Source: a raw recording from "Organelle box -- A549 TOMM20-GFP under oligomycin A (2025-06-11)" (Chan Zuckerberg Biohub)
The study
Live A549 human lung adenocarcinoma cells, endogenously GFP-tagged at TOMM20 (mitochondrial outer membrane), are given oligomycin A (0.5 or 5 µM), which blocks mitochondrial ATP synthase, or the vehicle DMSO, 3 h or 21 h before the first frame. Each of the six conditions has one well with nine fields, which may overlap and are not independent replicates.

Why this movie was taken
It is one field of the vehicle control, well 01: uninfected cells given DMSO 21 h before the first frame, with no oligomycin. It serves as a reference for the drug-treated wells. Top left: TOMM20-GFP. Top right: brightfield, one plane. Bottom left: nuclear stain. Bottom right: merge, GFP green and nuclear stain magenta. Spinning-disk confocal, 0.349 µm per pixel. Only three frames, at 21, 22 and 23 h after treatment, so cells can move, divide or detach unseen between them. GFP is a maximum projection that may not span the whole cell depth. Fluorescence is reduced in size and shown at fixed contrast with gamma 0.7; the brightest parts can saturate. Bleaching, drift and focus are not corrected. The field was not chosen for what it shows and may be uneventful.

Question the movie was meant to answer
What do the mitochondrial marker, nuclei and cells look like in vehicle-treated cells, and does anything change over these two hours?

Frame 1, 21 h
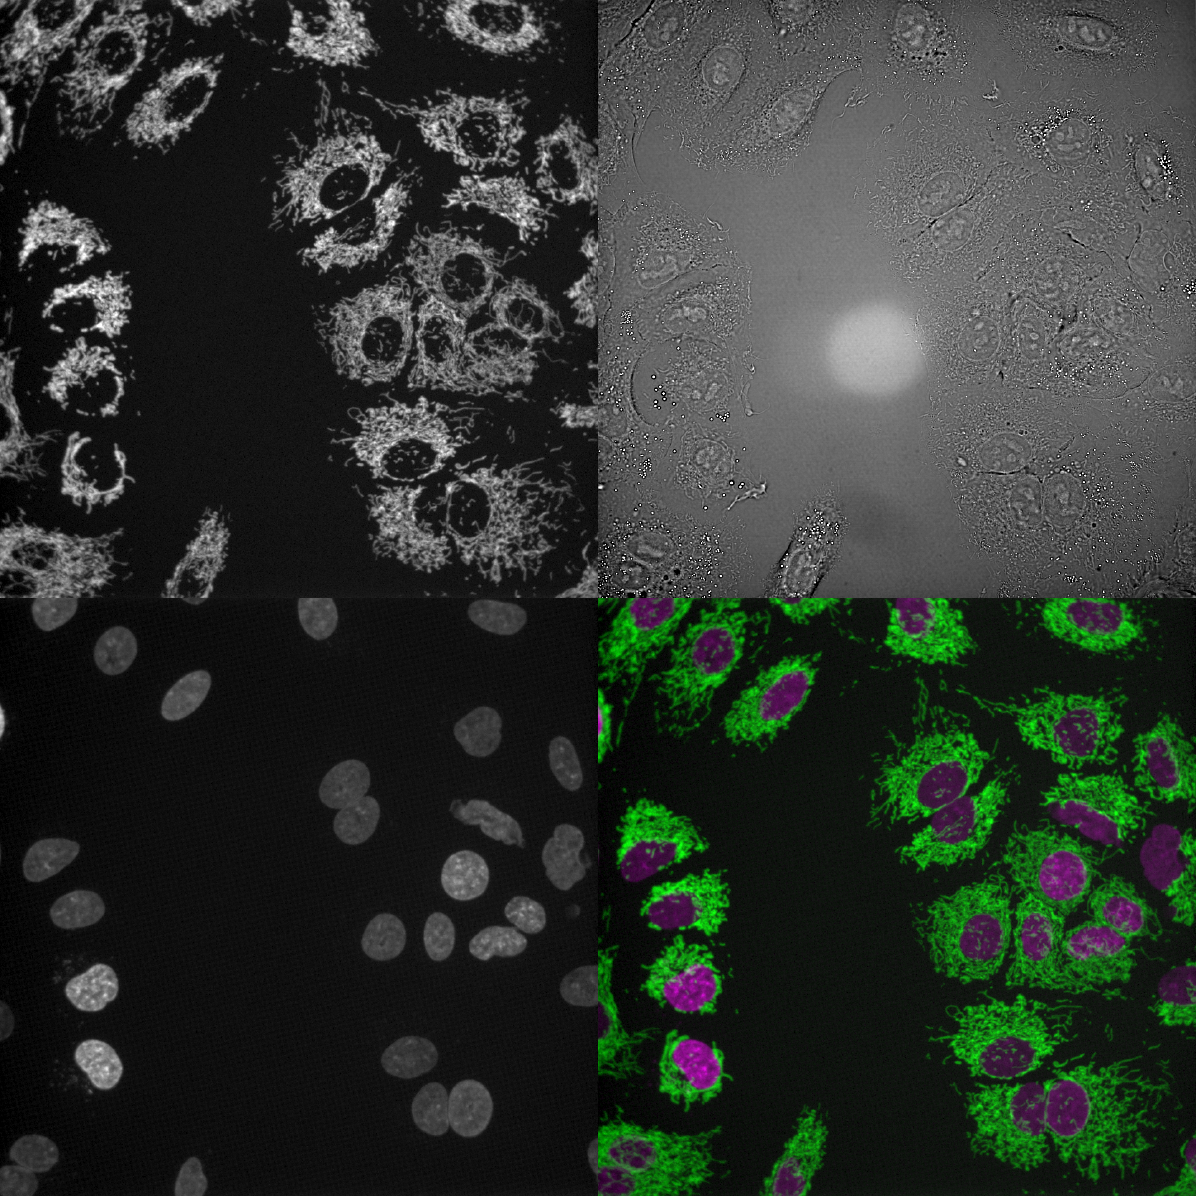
These A549 cells carry GFP on TOMM20, a receptor of the outer-membrane complex that imports nuclear-encoded proteins into mitochondria, so the marker shows mitochondrial shape and placement but not ATP output or membrane potential. Normally, respiration pumps protons across the inner membrane and ATP synthase uses their return to make ATP, while fusion, fission and microtubule transport remodel the network. Oligomycin blocks that synthase in the sister wells; these cells received only DMSO, so they show the baseline.

At 21 h the cells look healthy and adherent. They are spread flat, with nucleoli visible in brightfield, and they form loose groups around open substrate. Most mitochondria are tubules packed around the nucleus, with finer threads reaching the periphery. The network varies without any drug: clustered cells hold long, mesh-like tubules, while several cells across the gap have compact mitochondria massed to one side of the nucleus. The cell with the large lobed nucleus also has a lopsided network: TOMM20-positive mitochondria lie along its edge-facing side and in its indentation, and the other side is bare. Some may belong to a neighbour cut off by the field edge.

Most nuclei are smooth ovals and none is clearly mitotic, but a few are abnormal: one is wrinkled with faint buds at its ends, and a separate DNA-positive body about 5 µm wide, probably a micronucleus, lies near the lobed nucleus. Two neighbours across the gap stain two to three times more brightly than most nuclei of similar area, and both have faint stained puncta in the cytoplasm. That favours a heavier dye load, some of it perhaps in lysosomes, over extra DNA. Refractile granules in some cells are probably lipid droplets or other vesicles.

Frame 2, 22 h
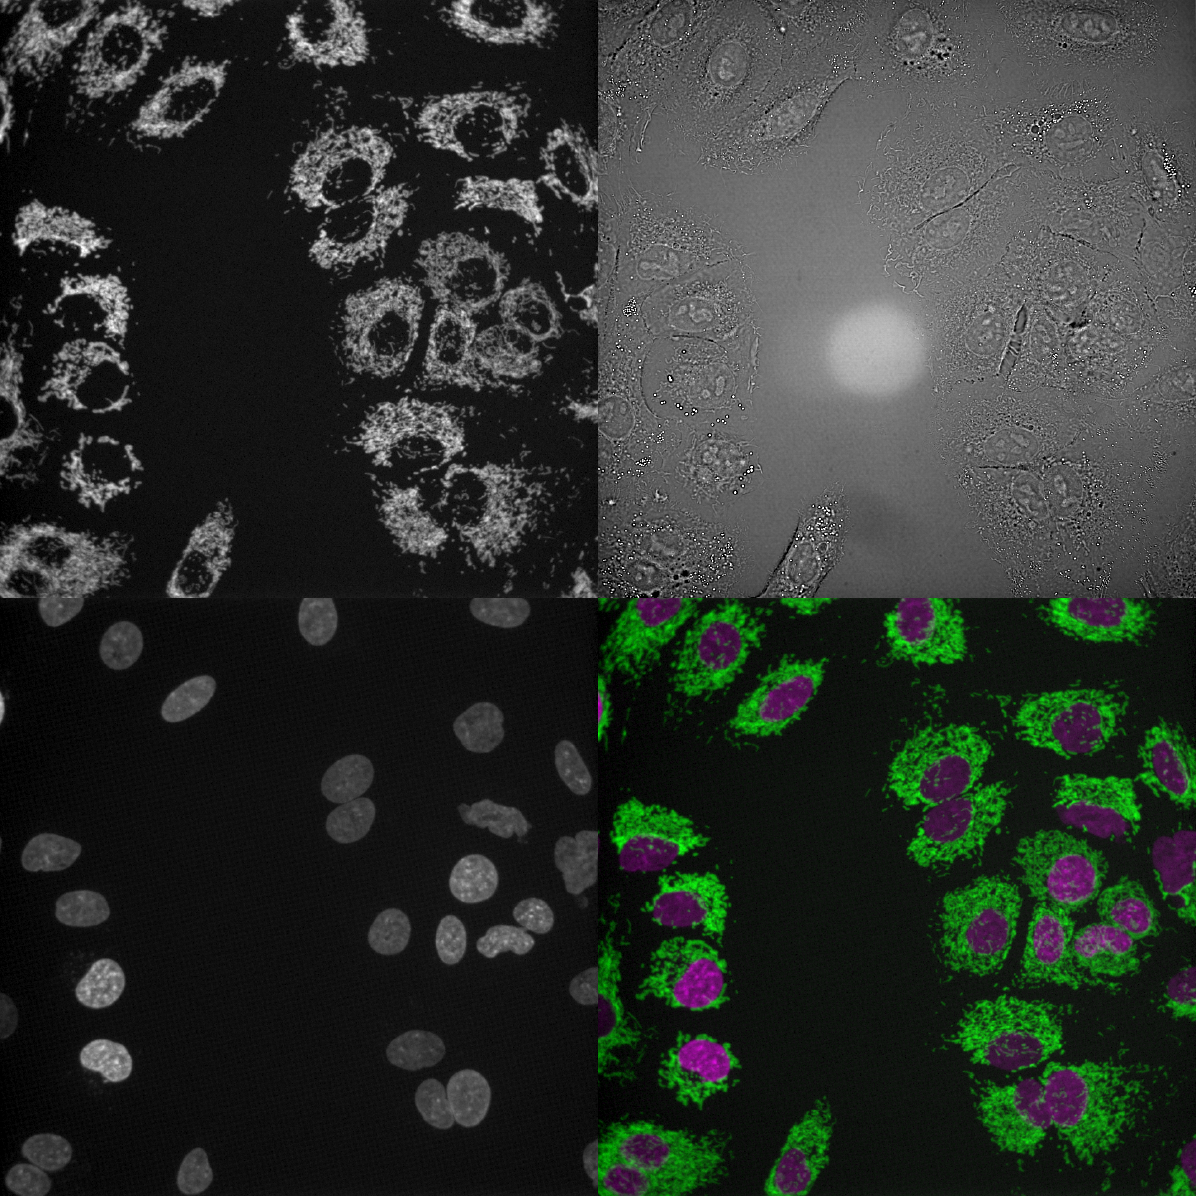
The mitochondrial network becomes shorter and more broken up across much of the field, even though these cells received no oligomycin. At 21 h many cells had long peripheral threads. Now their edges hold mostly short rods and dots, and the thick arc around one nucleus beside the gap has become a string of fragments. Connected tubule stretches are about a sixth shorter on average, with more free ends, and the largest loss of threads is in the pair of cells with touching nuclei below the central cluster. Fission outpacing fusion, probably through Drp1, would explain this. Because many cells change together, a shared cause such as light exposure or altered culture conditions is plausible; the slight thickening of the imaged tubules is too small for softer focus to explain most of the break-up.

The mitochondria also occupy about an eighth less area as peripheral threads shorten or draw inward. Total TOMM20-GFP signal falls by about 15%, which bleaching could explain, so it is not evidence of protein loss. In the central cluster, two neighbours' mitochondria draw apart and a cleft a few micrometres wide opens between them in brightfield, still crossed by thin strands, suggesting retraction or a loosened contact. The cell with the fragmented arc now has a more indented nucleus and prominent granules, but it remains attached. No division or death is evident.

TOMM20-positive strands now run along another side of the lobed nucleus and loop around a small DNA-positive body just beside it. This is probably the micronucleus-like body seen at 21 h, now much closer to the main nucleus.

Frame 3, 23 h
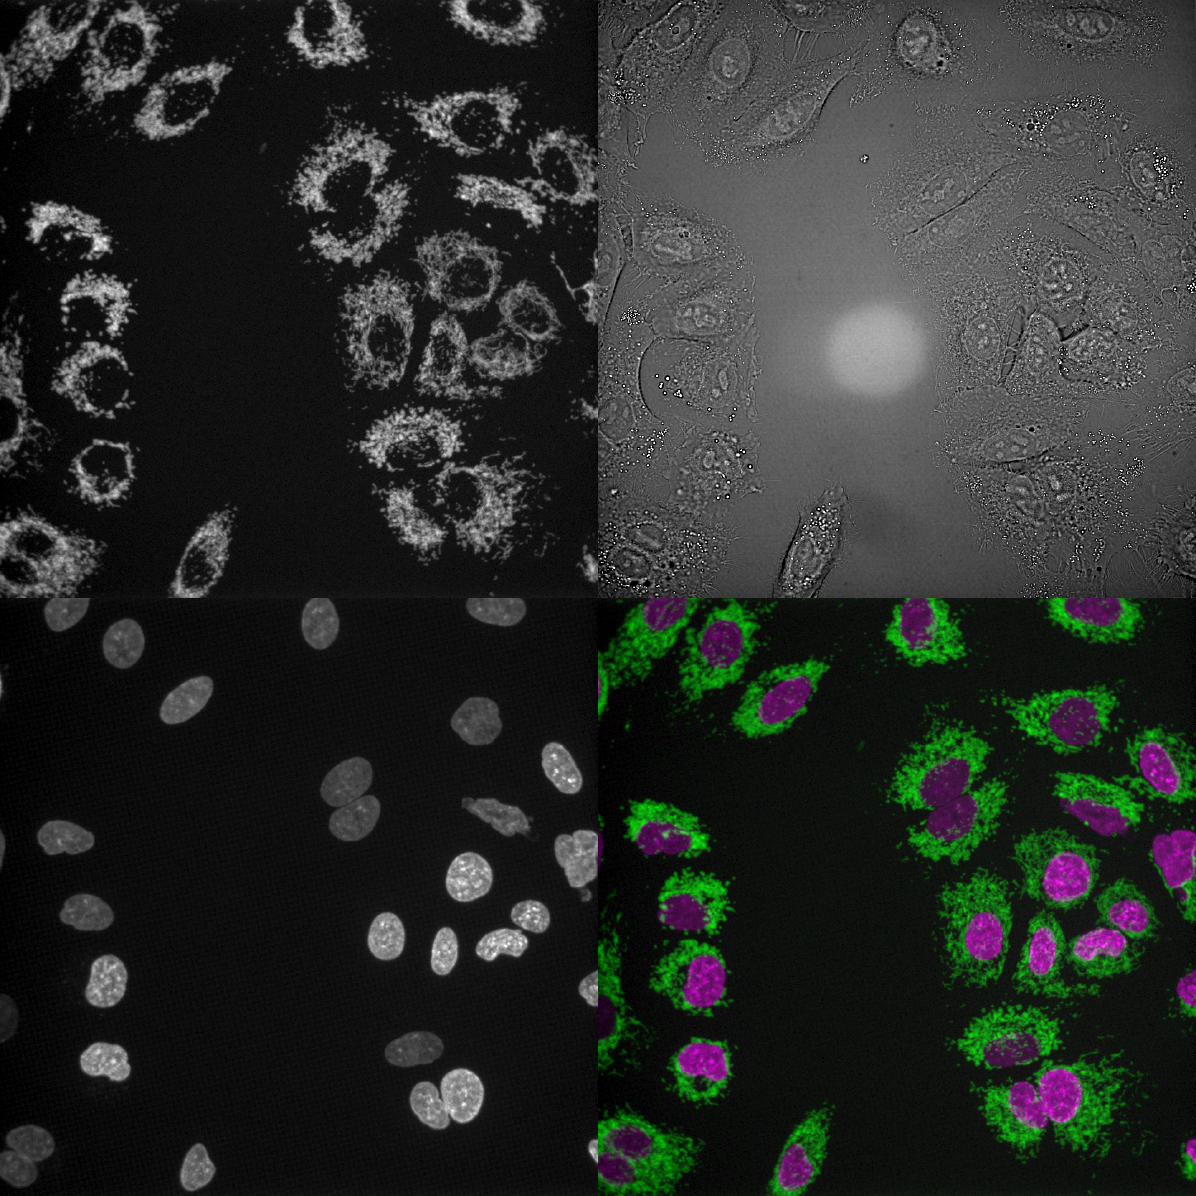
The mitochondria stay fragmented and draw in further, so the shift seen at 22 h did not reverse even without oligomycin. Short rods and dots dominate many cells, although finer strands persist in parts of the central cluster. The mitochondria now cover about a fifth less area than at 21 h. In the cell whose arc had broken up, they close into a tighter ring around the nucleus, with a small hollow left in the nuclear indentation, suggesting inward transport or cell retraction. Retraction also shows in brightfield: the cleft in the central cluster persists, bridged by thin strands; a second gap opens where neighbouring cells of that cluster meet; and fine fibres span new spaces at several other cell edges, as retraction fibres do when an edge pulls back from its adhesions.

Nearly half of the nuclei, including those of the central cluster and the pair with touching nuclei below it, now stain about 1.5 to 3 times more brightly, with stronger chromatin foci, while most others change by less than a third. This selectivity argues against a simple illumination change. Total stain per nucleus rises while area shrinks only modestly, so compaction alone cannot explain it; the nuclei have bound more dye or the bound dye fluoresces more. Greater uptake or reduced efflux is likely. In the two nuclei that were brightest from the start, intensity barely changes and the cytoplasmic puncta beside them have almost faded.

Light or dye stress could link these changes, but this is a guess. No division or death is evident, so this vehicle baseline drifts and drug-treated wells need time-matched comparison.

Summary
These A549 cells carry GFP on TOMM20, an outer-membrane import receptor. It reports mitochondrial shape and position, which fusion, fission and transport keep adjusting, but not ATP synthesis. With no oligomycin present, the cells should show the normal balance. At 21 h most held perinuclear tubules with threads reaching the periphery, though compact networks already existed across the gap. By 22 h many networks had shortened into rods and dots, one cell's thick arc had broken up, and a cleft had opened between two clustered neighbours. By 23 h the fragmentation persisted, the mitochondria covered about a fifth less area than at 21 h, and a second gap and thin fibres marked retracting cell edges. The broken arc had closed into a ring around the indented nucleus and a neighbouring signal-poor hollow, and nearly half the nuclei stained 1.5 to 3 times more strongly. Net fission plus partial contraction would fit, perhaps from light, dye or culture stress; softer focus explains little of it. The cells stayed attached, and I saw no clear division or death.

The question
The movie answers partly. Vehicle-treated cells are spread and adherent, with mostly oval nuclei, visible nucleoli and perinuclear TOMM20-positive tubules; the 21 h frame shows this best. Things do change: mitochondria are shorter at 22 h and remain so at 23 h, total TOMM20-GFP signal falls by about 30% over two hours (bleaching could explain this), and nuclear stain rises strongly in a subset of cells between 22 and 23 h. Two other fields of this well drift the same way, with fewer brightening nuclei. A field of the vehicle well dosed only 3 h before imaging drifts more, with cells rounding up by its third frame. A field given 5 µM oligomycin 21 h earlier also shortens its mitochondria and brightens its nuclei. The drift therefore needs no oligomycin and is not tied to 21 h in DMSO; it accompanies the imaging period, which points to light, dye or stage conditions without separating them. In other adherent cells, near-UV light delays mitosis at low doses (PMC12738901). Drug effects are best read from first frames or against time-matched vehicle fields.

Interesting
First, nuclear brightening is patchy and separable from mitochondrial break-up: the central cluster brightens by 23 h, while an adjacent pair stays dim despite fragmented mitochondria. I am confident of the pattern, not the cause. Total stain rises, so compaction alone is excluded. Dye efflux may differ between cells: about 6% of A549 cells in other work were a Hoechst-excluding side population, sensitive to verapamil and high in ABCG2 (PMC6000669), though that is far fewer than brighten here. Identify the dye, then test an efflux inhibitor, a membrane-integrity dye and unilluminated fields.

Second, the cell with the large lobed nucleus at the field edge holds its mitochondria to one side and keeps long strands at 22 and 23 h while others fragment. Some loop around a small DNA-positive body that brightens along with the main nucleus. It is probably a micronucleus, a sign of earlier chromosome missegregation, but ownership is uncertain. Membrane and lamin labelling with DNA content would help.

Third, a signal-poor hollow lies in the ring cell's nuclear indentation at 23 h. Stained puncta lay beside the same indentation at 21 h, so a lysosome-rich centrosome–Golgi region or a vacuole could displace mitochondria and press on the nucleus; this is a guess. Z-stacks with lysosome, Golgi and centrosome markers would distinguish these.

